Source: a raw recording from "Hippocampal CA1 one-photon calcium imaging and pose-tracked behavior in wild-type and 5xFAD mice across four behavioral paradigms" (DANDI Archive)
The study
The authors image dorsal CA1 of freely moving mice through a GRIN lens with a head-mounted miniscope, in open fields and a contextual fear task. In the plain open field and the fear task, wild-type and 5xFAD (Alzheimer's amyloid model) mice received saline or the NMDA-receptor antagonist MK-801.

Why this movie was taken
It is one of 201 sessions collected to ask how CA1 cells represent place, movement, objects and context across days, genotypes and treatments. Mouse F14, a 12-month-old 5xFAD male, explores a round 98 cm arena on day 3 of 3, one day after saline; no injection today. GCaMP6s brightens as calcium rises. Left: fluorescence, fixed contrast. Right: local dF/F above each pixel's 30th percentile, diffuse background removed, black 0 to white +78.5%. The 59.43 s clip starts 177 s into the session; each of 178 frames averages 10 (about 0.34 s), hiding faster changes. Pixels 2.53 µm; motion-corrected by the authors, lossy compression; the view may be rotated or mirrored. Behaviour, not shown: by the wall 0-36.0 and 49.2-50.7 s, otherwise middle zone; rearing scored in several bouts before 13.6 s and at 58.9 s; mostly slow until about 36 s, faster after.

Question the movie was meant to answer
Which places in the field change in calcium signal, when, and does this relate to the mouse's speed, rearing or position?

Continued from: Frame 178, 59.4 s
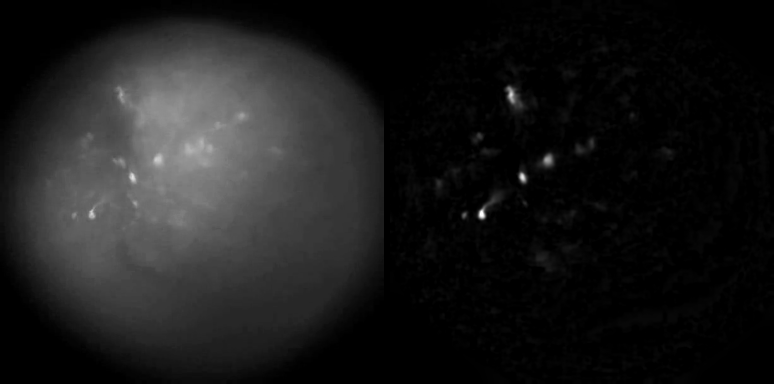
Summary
Dorsal CA1 neurons let calcium in when they spike; GCaMP6s brightens, then fades as calcium is cleared, here with a half-time of about 0.6-0.9 s, giving a slowed report of spiking. Over 59 s, the network moved between sparse states and brief, broader recruitments, with changing membership. One two-lobed source, whose lobes rose and fell together, burst repeatedly at the wall (7.1-14.4, 16.5, 26.2, 29.5, 31.9-35.3 s) and in the middle zone (41.0, 44.0, 47.7, 54.1, 56.4 s), while its neighbour often fired at other times (16.1, 22.8-25.2, 36.6, 58.1 s). Broader groups joined around 10-12, 26.5, 30 and, most strongly for the wall, 33-34 s. As the mouse left the wall and sped up at 36.0 s, a mostly different set fired, followed by rapid handovers (37.6-40.0 s) and further recruitments (41.6, 44.0, 51.4, 54.4 s). A small cell with a curved process flared by 58.4 s. Staggered, opposing changes point to real firing in the sharper cells; slight focus shifts could add to blurred rises.

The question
The movie answers where and when clearly, but the link to behaviour only partly. Changes concentrate in and around the dim patch and in the brighter tissue; much of the remaining field stays near baseline. Activity was lowest while the mouse was nearly still (0-6 s) and generally higher after 36 s, and across 2-s periods it rose with speed. Slow drift over the clip could produce part of this, and in other mice of the dataset the same relation ranged from absent to strong. In another amyloid model, CA1 calcium event rates were higher in running than in quiet waking [PMC9723144]. Speed is not required: a recruitment as broad as most later ones occurred at about 3 cm/s (33-34 s), and strong firing began as the mouse slowed (44.0 s). Rearing had no consistent effect: two early bouts were nearly silent, later ones fell within recruitments that began before them, and the last strong cell rose before the bout at 58.9 s. Zone alone does not select cells: about half of the clearly active sources fired both at the wall and in the middle zone, with others seen only in one. Place coding is plausible, not shown.

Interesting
First, adjacent cells beside the dim patch take turns firing (16.1, 22.8-25.2, 38.6 s). They could have different place fields, as nearby CA1 cells show no clustering of fields [PMC12933062], or inhibit each other through interneurons. I am fairly sure of separate firing, unsure of cause. Extracting each cell's trace and comparing position maps over many laps, then silencing interneurons, would test this.

Second, part of one ensemble returns: the upper-edge cell, a pair in the dim patch and the neighbour fire at 36.6-38.3 s and again at 57.1-58.1 s, the two fastest periods. It could reflect speed, a similar place or chance; confidence is low. By contrast, the bead-like rows at 33 and 53.4 s look alike but lie on different sites. Position maps over the whole session would test the repeat.

Third, a small cell's soma and curved process brighten together (58.4-59.4 s), perhaps from back-propagating spikes into a proximal dendrite. I am moderately sure they belong together; overlapping neuropil remains possible. Faster two-photon imaging of sparsely labelled cells would show whether signal starts at the soma.

